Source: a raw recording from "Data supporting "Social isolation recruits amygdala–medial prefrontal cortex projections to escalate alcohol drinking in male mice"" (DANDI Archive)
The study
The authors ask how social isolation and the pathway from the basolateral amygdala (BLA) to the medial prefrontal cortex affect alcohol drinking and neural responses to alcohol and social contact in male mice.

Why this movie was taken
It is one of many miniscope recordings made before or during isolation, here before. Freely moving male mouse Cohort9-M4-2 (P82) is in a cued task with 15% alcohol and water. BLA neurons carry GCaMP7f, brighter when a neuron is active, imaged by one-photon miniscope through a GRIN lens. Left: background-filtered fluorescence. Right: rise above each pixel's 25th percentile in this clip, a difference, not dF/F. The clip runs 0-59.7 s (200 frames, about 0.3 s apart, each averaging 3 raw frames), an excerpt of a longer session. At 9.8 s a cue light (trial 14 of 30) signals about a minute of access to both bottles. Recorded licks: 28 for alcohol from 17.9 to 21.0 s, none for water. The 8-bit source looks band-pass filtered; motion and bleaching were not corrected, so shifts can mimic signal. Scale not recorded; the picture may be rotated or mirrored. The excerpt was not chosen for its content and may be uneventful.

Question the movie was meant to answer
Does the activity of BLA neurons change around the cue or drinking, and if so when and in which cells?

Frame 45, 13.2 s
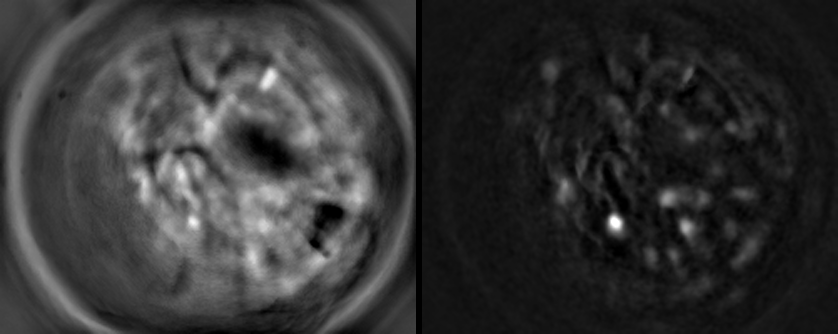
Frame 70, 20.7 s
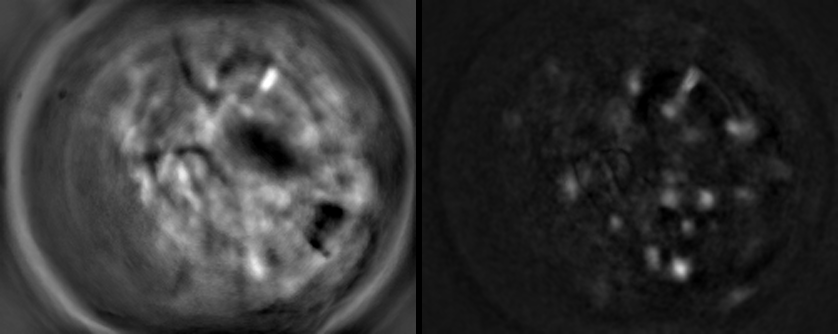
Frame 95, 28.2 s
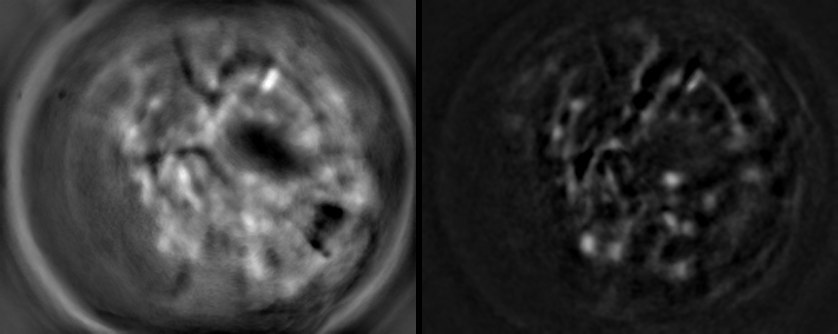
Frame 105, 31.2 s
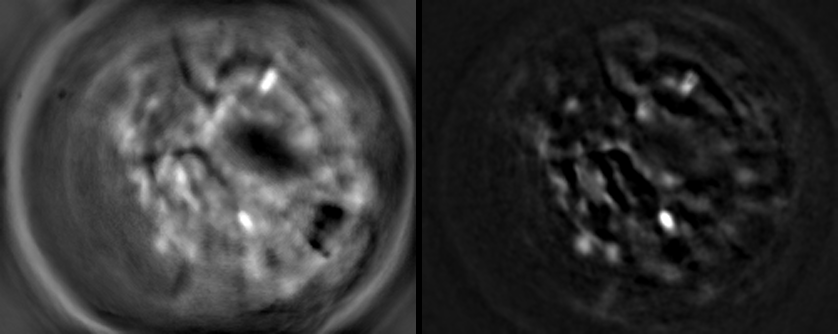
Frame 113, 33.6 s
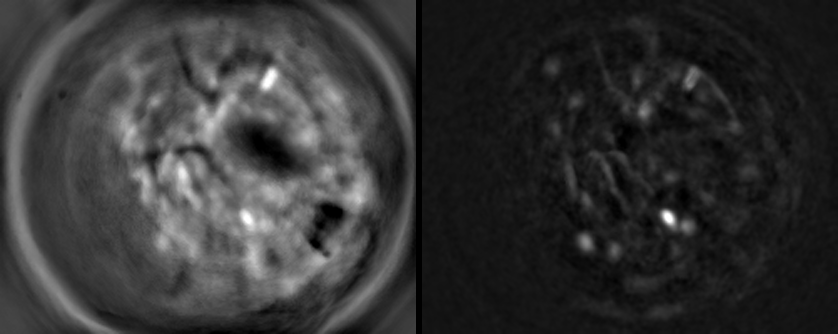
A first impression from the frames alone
A silent BLA cell climbs throughout the lick bout and peaks just after its end. Seen: the cell sits at its low level until 18.6 s, climbs steadily during the alcohol licks (17.9-21.0 s), peaks at 21.9 s and is about half as strong by 25.8 s. Vessel outlines are faint for most of the climb, so movement explains it poorly. It does not approach that level again. Inference: the ramp looks more like accumulation over licks, or a delayed consummatory or post-ingestive signal, than a response to lick onset. GCaMP summation over repeated spikes could produce the same ramp from constant firing. It is the best drinking candidate, but there is one bout only and other cells burst without licks.

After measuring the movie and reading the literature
An amygdala cell's glow builds during one drink
In one mouse, one amygdala neuron out of 63 bright spots glowed steadily brighter through most of a single three-second bout of alcohol licking and then faded, but such rises are common in the recording, so drinking may not be the cause, and the firing behind the climb cannot be recovered from one bout.

What cannot be tested comes first: this cell's other alcohol and water bouts were not available, and the chance tests that could be run do not favour a drinking response.

The observation itself is real, for 1 of 63 sources in 1 bout. A compact BLA source is at a local low until 18.6 s, climbs through the alcohol licks, peaks at 21.6-21.9 s and is at half height by 25.2 s. The rise is about 65 units against noise of 1.3. The image moves at most 0.47 px from its median position during the climb, and demixing separates the cell from its neighbour. 'Silent' is too strong: excursions elsewhere reach 30% of the rise. Averaging three frames limits timing to 0.3 s but cannot create a 3-s climb; the excerpt is what prevents a repeat test.

Is it linked to drinking? Thirty of 63 sources make a comparable rise somewhere in the minute; the bout contains 1, against 1.15 expected. Two sources peak near the bout's end; 24% of random placements give at least as many. In the only other clip with a long bout, two do, and 19% of placements match that. This cell alone matches only 3.7% of placements, but it was picked from 63. Every long still stretch in the clip begins at 18.0-19.8 s, so stillness and licking cannot be separated.

What does the climb mean? Steady firing summed with a 3-5 s decay fits to the noise. That slow decay is assumed, however: if fluorescence decays in 1-2 s, as the fastest events in this movie do, firing must grow 1.3- to 2.2-fold in the core, and more in far-side pixels. In slice boutons the indicator itself decays in about 0.1 s, so slow calcium or continued firing must contribute. I lean to steady firing at 60:40. The peak after the last lick does not show a post-ingestive signal, and lick-clock precision is unknown to me.

The source paper already reports BLA neurons responding to alcohol, water or licking in this task and scores them over 3 s from bout onset. This cell would fit if it repeated. What would be left as new is the within-bout climb and late peak, seen once. I could not see the figures, and the text read does not mention it.

My reading: an ordinary burst, about as likely chance as bout-linked. The deciding test is the same cell over all bouts of the session, with varied bout length, water bouts and spike inference.

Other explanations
Mutually exclusive causes:
1. Coincidence, about 50%. For: matches are no commoner at the real bout than at random placements. Against: 3.7% for this cell alone; in the constant-drive fit, duration 3.08 s resembles the 3.1 s bout, found post hoc and model-dependent.
2. Firing with licking, taste or swallowing, about 23%. For: onset during the bout, 0.7-1 s after the first lick. Against: one bout; not above chance.
3. Posture or stillness at the spout, about 15%. For: every 3.3-s stretch with motion at or below 0.5 px in the clip starts at 18.0-19.8 s and coincides with this rise, so stillness and licking cannot be separated. No behaviour video was examined.
4. Lick tally, about 6%. For: growing drive is required if the decay is fast. Against: constant drive suffices if it is slow; no bouts of different length for this cell.
5. Delayed or post-ingestive signal, about 4%. For: the peak is after the last lick, and a declining tail of firing is allowed. Against: it begins during licking; 3 s is too short for blood alcohol (established knowledge).
6. Motion, focus, neighbour bleed, about 2%. Against: at most 0.47 px; NMF isolates the event. An unchecked lick-to-imaging clock offset could shift all timings.

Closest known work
Nearest: PMC13633117 (opened). Same dataset, region, task and indicator; BLA neurons excited by alcohol, and clusters of time courses. Differs: averages over bouts. Left as new: only the single-bout climb with a peak after the last lick, unreplicated.
PMC10984017 (opened by keyword): earlier preprint, same response class.
PMC11033178 (opened by keyword): rat central amygdala single units during alcohol intake, with approach, first-lick and exit changes and lick-entrained firing. Differs: other nucleus, spikes, approach/exit changes mainly decreases.
PMC12045362 (opened by keyword): jGCaMP7f half-decay 77 ms after 1 and 126 ms after 10 pulses in slice boutons. Same indicator; different compartment and cell type. Against my summation reading, since the decay here is tens of times slower and may include continued firing or slow calcium.
PMC7529459 (abstract only): BLA CaMKII neuron activity follows reward retrieval.

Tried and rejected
Movement: rejected as source of the rise. Bleed-through: rejected for the main rise. First NMF run failed on a library argument and was rerun.
Withdrawn from my first version: that growing drive is ruled out (the comparison in a check fixed tau at 2-6 s; a check removes that limit); that stillness without the rise exists (a check finds no 3.3-s still stretch that starts outside 18.0-19.8 s).
Against my constant-drive reading: far-side pixels give tau 8.9 s, not 5.2, and favour some growth at every tau; with tau 1 s the inferred core drive grows from 15 to 77.
No population response: mean change over all sources is -0.79, one riser, one faller. rec_16131749: the (179, 85) cell is weak (filtered amplitude about 13), and its fitted drive starts at 39.15 s, 0.65 s before the first lick, so the delay does not repeat.
The raw-data processing: 3-frame averaging limits timing to 0.3 s and cannot make a 3-s climb; band-pass filtering and a clip-wide percentile make amplitudes relative; the one-minute excerpt prevents testing repetition and leaves slower trends and other bouts unseen.

